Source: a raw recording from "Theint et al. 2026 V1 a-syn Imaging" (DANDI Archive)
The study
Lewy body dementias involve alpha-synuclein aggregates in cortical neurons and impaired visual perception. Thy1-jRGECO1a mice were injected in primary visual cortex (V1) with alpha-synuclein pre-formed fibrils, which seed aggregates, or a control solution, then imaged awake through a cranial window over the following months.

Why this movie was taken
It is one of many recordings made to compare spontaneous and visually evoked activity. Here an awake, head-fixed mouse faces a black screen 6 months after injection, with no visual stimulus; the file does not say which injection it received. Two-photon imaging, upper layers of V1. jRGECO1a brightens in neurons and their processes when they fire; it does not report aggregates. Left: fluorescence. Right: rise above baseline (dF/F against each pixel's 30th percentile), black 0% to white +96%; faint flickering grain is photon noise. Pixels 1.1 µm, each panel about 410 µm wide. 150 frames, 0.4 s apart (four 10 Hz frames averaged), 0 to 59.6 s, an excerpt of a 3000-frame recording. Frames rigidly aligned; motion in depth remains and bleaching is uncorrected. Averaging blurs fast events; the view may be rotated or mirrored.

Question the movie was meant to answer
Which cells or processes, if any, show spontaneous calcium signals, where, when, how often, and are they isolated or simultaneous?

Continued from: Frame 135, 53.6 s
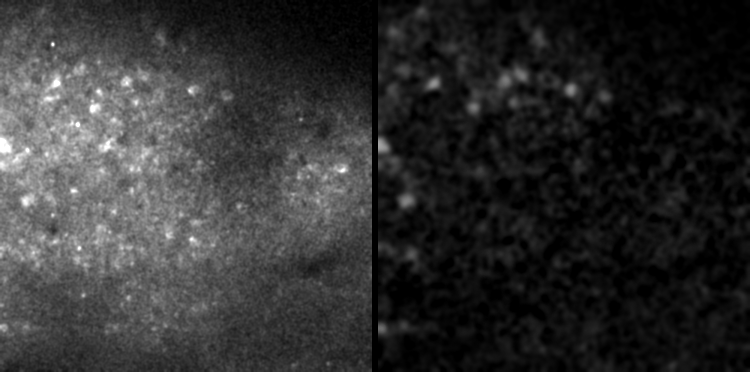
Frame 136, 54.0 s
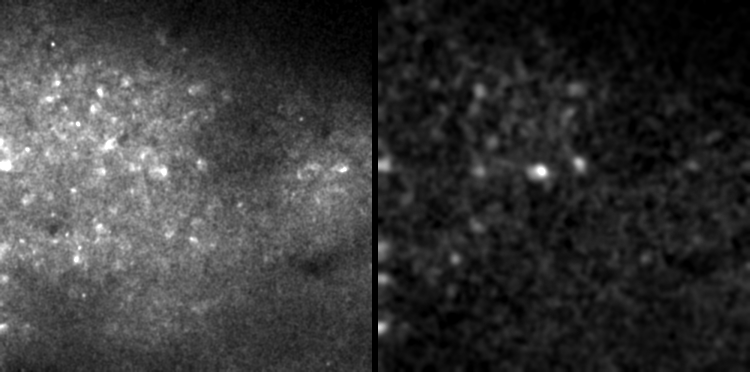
The network hands over from the fading group to two other neurons. A soma-sized source in the labelled tissue, near baseline at 53.6 s, now exceeds the display limit. A second, the neuron beside the vessel-like shadow about 40 µm away, rises with it to about +85%, and both match newly bright fluorescent spots. A faint line leading from the stronger cell may be a calcium-filled dendrite. Spike bursts in both neurons are plausible, perhaps through common input: the same two cells also rose together at 4.4, 18.4 and 24.4 s.

Most group cells are now close to baseline, with about a quarter of their peak left after 0.8 s, the same course as after the first event, when the neuron beside the shadow likewise fired as the group faded. The neuropil has risen again to nearly 20% over much of the field, so broad input may be returning. Some fine structure differs slightly in this frame, which suggests a small displacement of the tissue, perhaps the animal moving; it is too small to create signals this strong. The weak scattered sources remain only candidates.

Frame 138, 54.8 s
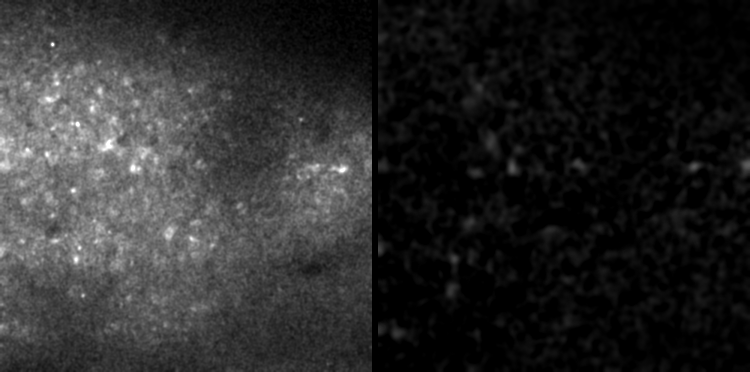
The network falls back towards silence after a short, staggered run of cell signals. The neuron dominant at 54.0 s drops to half by 54.4 s and is gone by 54.8 s. Meanwhile its neighbour beside the vessel-like shadow strengthens to a peak above +100% at 54.4 s, then leaves only a trace. These opposite courses show separate spike bursts followed by calcium clearance, since a uniform loss of signal would dim both together.

A source beyond the shadow, about 125 µm from that neighbour, and another in the lower labelled tissue also peak at 54.4 s and leave faint traces in place. The first is at the position of the neuron that fired with the same neighbour at 52.8 s, so this pair has been active together again, perhaps through common input.

By 54.8 s almost all cells and neuropil are near baseline. Falls this quick fit an indicator that halves in under 0.2 s (PMC6181368). The tissue looks slightly displaced at 54.4 s and nearly back in place at 54.8 s, so small movement may add to the last changes without explaining them. The earlier broad rise, which has now subsided, could be neuropil activity.

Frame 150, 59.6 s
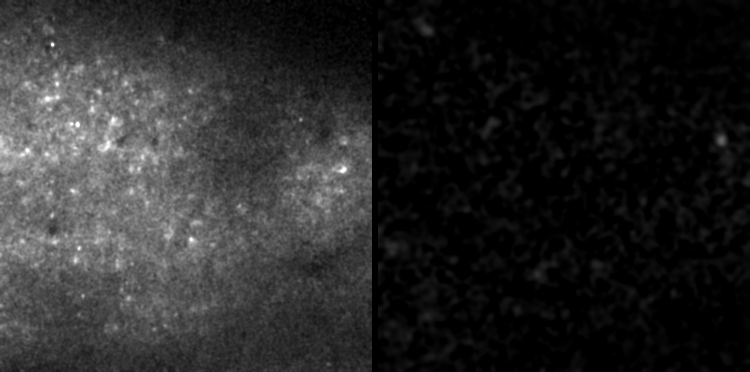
The network ends the excerpt in sparse firing, with no third group event. At 55.2 s a neuron beyond the vessel-like shadow rises alone to about +50%, at the position active at 19.6-20.4 s, and fades within a frame. At 56.0 s a soma-sized source in the upper labelled tissue reaches about +50% and holds at 56.4 s, when two weaker ones strengthen, one lower in it and one in the dimmer tissue below. Each matches a brighter fluorescent spot, and all are gone by 57.2 s. The second sits where a weak trace remained at 54.8 s and is not evident at 55.6 s, so that neuron has probably fired again. Brief shared input is possible.

The field is nearly silent at 58.0-58.4 s. Two or three weak sources over a faint mottled rise at 58.8 s have faded by 59.2 s, when one neuron beyond the shadow is raised with a matching spot; it is weaker but still up at 59.6 s. The faint rise is too small and brief to assign, and the border sources at 55.6 s cannot be identified as cells.

Over the minute, most signals are isolated or loosely staggered. Two stronger group events, at 23.6 and 53.2 s, recruit the same local cells and are best read as shared firing, with only slight tissue movement around them.

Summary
In this awake visual cortex, neurons fire without visual stimulation, and calcium entering with spikes brightens jRGECO1a in their somata and processes. Recurrent circuits, thalamic input and arousal probably drive this activity. For most of the minute, only one or a few soma-sized sources rise at once, with lulls such as 10.8–11.2 and 16.0–16.8 s. The clearest single-cell events hold one position: 6.0–7.6 s beyond the vessel-like shadow, 14.8 s, 29.6 s, 40.0–40.8 s, and the neuron beside the shadow at 50.0–50.4 and 52.4–52.8 s. jRGECO1a in Thy1 mice halves in about 0.11–0.18 s (PMC6181368), so brief bursts vanish within a frame and signals lasting a second mean continued spiking.

Twice, at 23.6 and 53.2 s, about eight to ten somata on the strongly labelled side rise together with nearby processes and neuropil. The same cells take part both times, and both groups fade in place at the same pace: about half is left after 0.4 s and a quarter after 0.8 s. Outside the active cells about nine tenths or more of the fine structure is unchanged throughout, so movement in depth does not explain the events, though slight displacement accompanies and follows both.

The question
Largely answered. Soma-sized sources, probably neurons, show spontaneous signals on both sides of the shadow and occasionally in the dimmer lower tissue. Most are isolated or loosely staggered, usually zero to a few at a time; at 50.8–52.4 s two neighbours even follow opposite courses. Simultaneous group signals occur twice strongly (23.6, 53.2 s) and once weakly (4.0 s, one very strong cell, three weaker ones and a field-wide rise of about 15–25%). Processes and local neuropil rise clearly only in the two strong events; smaller field-wide rises, as at 10.4 and 40.0 s, may be neuropil. The order of firing inside a group is hidden by the 0.4 s frames. Reliable rates cannot be given from one minute, but several cells fire repeatedly. One mouse with unknown injection says nothing about alpha-synuclein's effect.

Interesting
1. The two strong events, about 30 s apart, recruit the same local group, down to individual processes. This looks like an ensemble engaged by common input, perhaps arousal or movement; slight tissue displacement around both fits a moving animal but does not prove it. I am confident of the overlap, not of the cause. Pupil and running records, and the rest of the 3000 frames, would test it.

2. The neuron beside the shadow fires at 4.0–4.8, 19.6, 24.4–25.2, 50.0–50.4, 52.4–52.8 and 54.0–54.4 s, and more weakly at 18.4 and 40.4 s. A neighbour about 40 µm away is often raised close in time (r about 0.55, above every time-shifted comparison within this minute), though their peaks are commonly staggered. A cell about 125 µm away joins only at 52.4–52.8 and 54.4 s, so that pairing rests on one short period. Shared input is as likely as coupling; the full recording would decide whether the link lasts.

3. A few puncta stay bright from 0 to 59.6 s without a matching rise. jRGECO1a is known to accumulate in lysosomes with long expression in mouse cortex (PMC4846379), which is a likely source; lipofuscin is another. Spectral imaging, then histology including a lysosome marker and phosphorylated alpha-synuclein, could identify them.

